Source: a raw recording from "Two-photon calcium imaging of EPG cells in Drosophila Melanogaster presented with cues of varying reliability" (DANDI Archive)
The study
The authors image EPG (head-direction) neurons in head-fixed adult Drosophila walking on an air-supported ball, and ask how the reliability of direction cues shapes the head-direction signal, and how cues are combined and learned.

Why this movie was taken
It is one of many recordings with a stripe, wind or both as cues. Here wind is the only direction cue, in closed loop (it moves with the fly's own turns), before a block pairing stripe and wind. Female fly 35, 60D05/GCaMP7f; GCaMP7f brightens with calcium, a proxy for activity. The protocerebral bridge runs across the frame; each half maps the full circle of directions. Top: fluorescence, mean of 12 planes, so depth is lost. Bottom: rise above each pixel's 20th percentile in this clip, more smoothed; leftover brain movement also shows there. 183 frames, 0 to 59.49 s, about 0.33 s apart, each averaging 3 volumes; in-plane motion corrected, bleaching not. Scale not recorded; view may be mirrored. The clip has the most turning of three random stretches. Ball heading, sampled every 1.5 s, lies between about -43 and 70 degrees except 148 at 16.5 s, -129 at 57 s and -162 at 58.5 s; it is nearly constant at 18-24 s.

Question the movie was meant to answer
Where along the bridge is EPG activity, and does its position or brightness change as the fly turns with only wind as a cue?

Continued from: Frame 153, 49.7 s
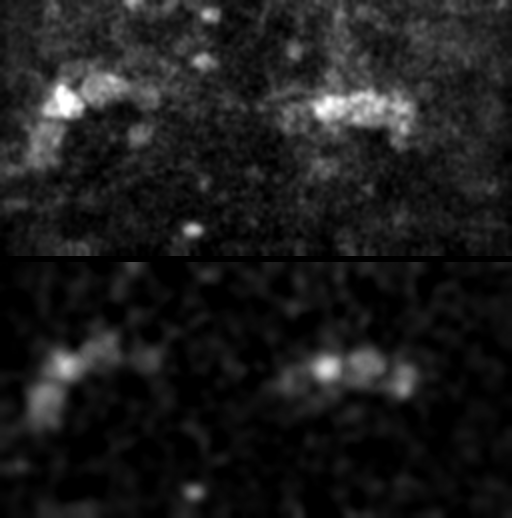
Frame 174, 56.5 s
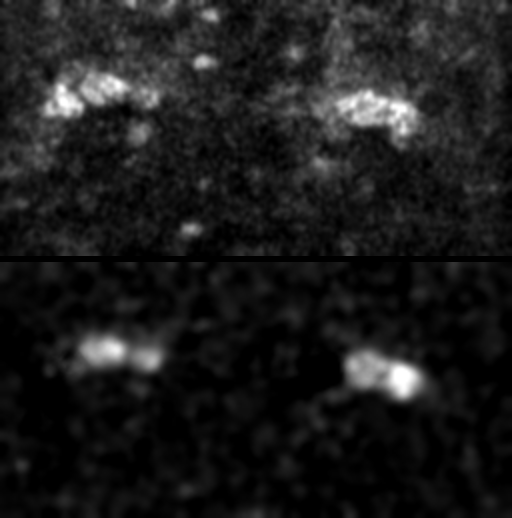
The EPG bump faded, moved one way, then swung back and re-formed compactly as a large turn began. By 51.0 s GCaMP7f had weakened in both halves, so the strength and breadth at 49.7 s did not last. By 53.0-53.3 s activity was strong in the outer left and more medial right glomeruli, shortly after heading had risen from 6 to 56 degrees. At 54.3 s it had rotated back about two glomeruli, to the left medial neighbour and the right copy's lateral glomerulus, as heading fell to -3. By 55.6 s it slipped partly the other way and dimmed although heading continued to -43, so it did not follow that step.

By 56.5 s each copy occupied two glomeruli, about one further medially on the left and laterally on the right. Vacated neighbours fell to baseline, consistent with strong inhibition.

Heading falls from -43 to -129 degrees between the 55.5 and 57.0 s samples. The bump moved opposite to its excursion near 16.3 s, when heading rose to 148 degrees, as expected if it tracks turn direction. Its shift is smaller than the turn, however, and PEN self-motion input could suffice without wind.

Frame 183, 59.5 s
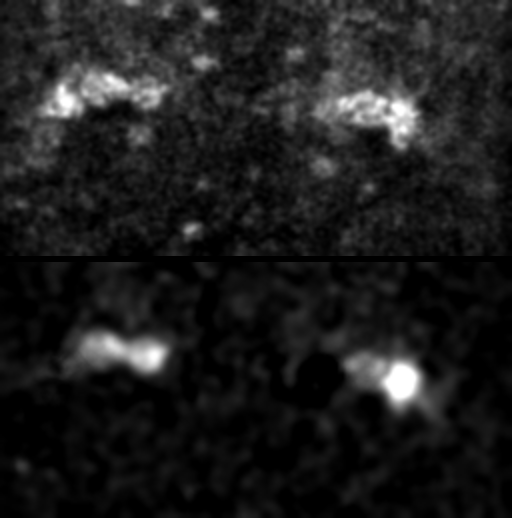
The EPG bump made a brief excursion back and then returned, ending compact in almost the same glomeruli. Until 56.9 s it finished its last shift, with GCaMP7f strengthening in the two more medial glomeruli of the left copy and the lateral one of the right. By 57.5 s the inner left glomerulus joined. By 58.5 s it was the strongest on the left, while the most medial active left glomerulus had faded and the right copy grew weaker, broader and more medial, a matched shift of about one glomerulus. Both copies had reversed by 59.5 s, and the right copy's lateral glomerulus brightened strongly while a more medial right glomerulus sank below baseline, consistent with renewed drive and inhibition.

PEN input could drive both moves, but heading goes further the same way, from -129 to -162 degrees between 57.0 and 58.5 s, so the bump's backward shift is the wrong direction for tracking. Continuing to track would have carried it into the medial left and lateral right glomeruli, which stay silent. The offset has therefore probably slipped by more than 90°. With wind alone, this bump usually follows turns, but varies in strength and sometimes loses its offset.

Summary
EPG neurons hold direction as a bump of activity, copied in each half of the bridge. From other work, recurrent excitation and broad inhibition keep it compact, PEN neurons rotate it during turns (PMC5440168), and ring neurons deliver anchoring cues such as wind (PMC9477501). Only EPG calcium is seen here, so those inputs are inferred.

The copies moved together: when the left shifted laterally, the right shifted medially. The bump rotated at 2.3-3.3 s, held until about 7.2 s and swung back, each time with the fly's heading. It stepped away and returned at 11-14 s although sampled heading was steady. Its clearest excursion, at 15.0-18.0 s, paralleled a turn of about 150 degrees and its return. At 20.3 s it shifted for four seconds at constant heading. It nearly faded at 27.5 s, recovered, jumped at 30.7 s with a turn, split at 36.6-37.3 s, and changed over between distant positions at 43.1-44.8 s. It followed the start of the final large turn at 56.5 s, then slipped.

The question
Activity occupies usually one to three neighbouring glomeruli per half, in the lateral left half and the medial and middle right half, about eight glomeruli apart. The medial left and lateral right glomeruli stay silent, so the bump uses only about half its range.

Its position does change as the fly turns. Of 19 sampled heading changes of at least 25 degrees, the bump moved in the matching direction in 16, and step sizes correlate at about 0.7-0.8. The match is imperfect: the offset varied with a standard deviation of about 39°, against 8° in one later recording of this fly with a stripe. Departures at 12, 21-24, 45 and 57-59 s are the main lapses. Total bridge signal also tends to be higher when the fly turns more (rank correlation about 0.55), but this weakens to about 0.3 once background and bump position are allowed for, so it is suggestive. Bleaching cannot explain the recoveries. Without a cue-free comparison, wind cannot be separated from self-motion.

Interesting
1. The bump shifted about 65° at 20.3 s and stayed there until about 24 s while heading was constant. It visited the same place at 11.4-12.7 s, also at steady heading. This could be drift, or a late wind correction. I am fairly sure of the shifts, unsure of the cause; slight brain movement accompanies the second. Full-rate heading, and repeats with wind off or rotated, would separate these.

2. Paired peaks at 36.6-37.3 s, and the changeover with silent glomeruli between at 43.1-44.8 s, suggest two EPG groups competing, so the bump sometimes jumps rather than slides. Confidence is moderate, because averaging three volumes could blur a fast excursion. Single-volume analysis or faster imaging would test this.

3. The bump fades when net heading is flat (27.5 s) and recovers with turning. In one recording of another fly under wind alone, the bump also faded while heading was constant and returned when it changed. Movement or arousal may set bump strength when cues are weak. Walking speed, compared with bump strength across flies and cues, would test this.

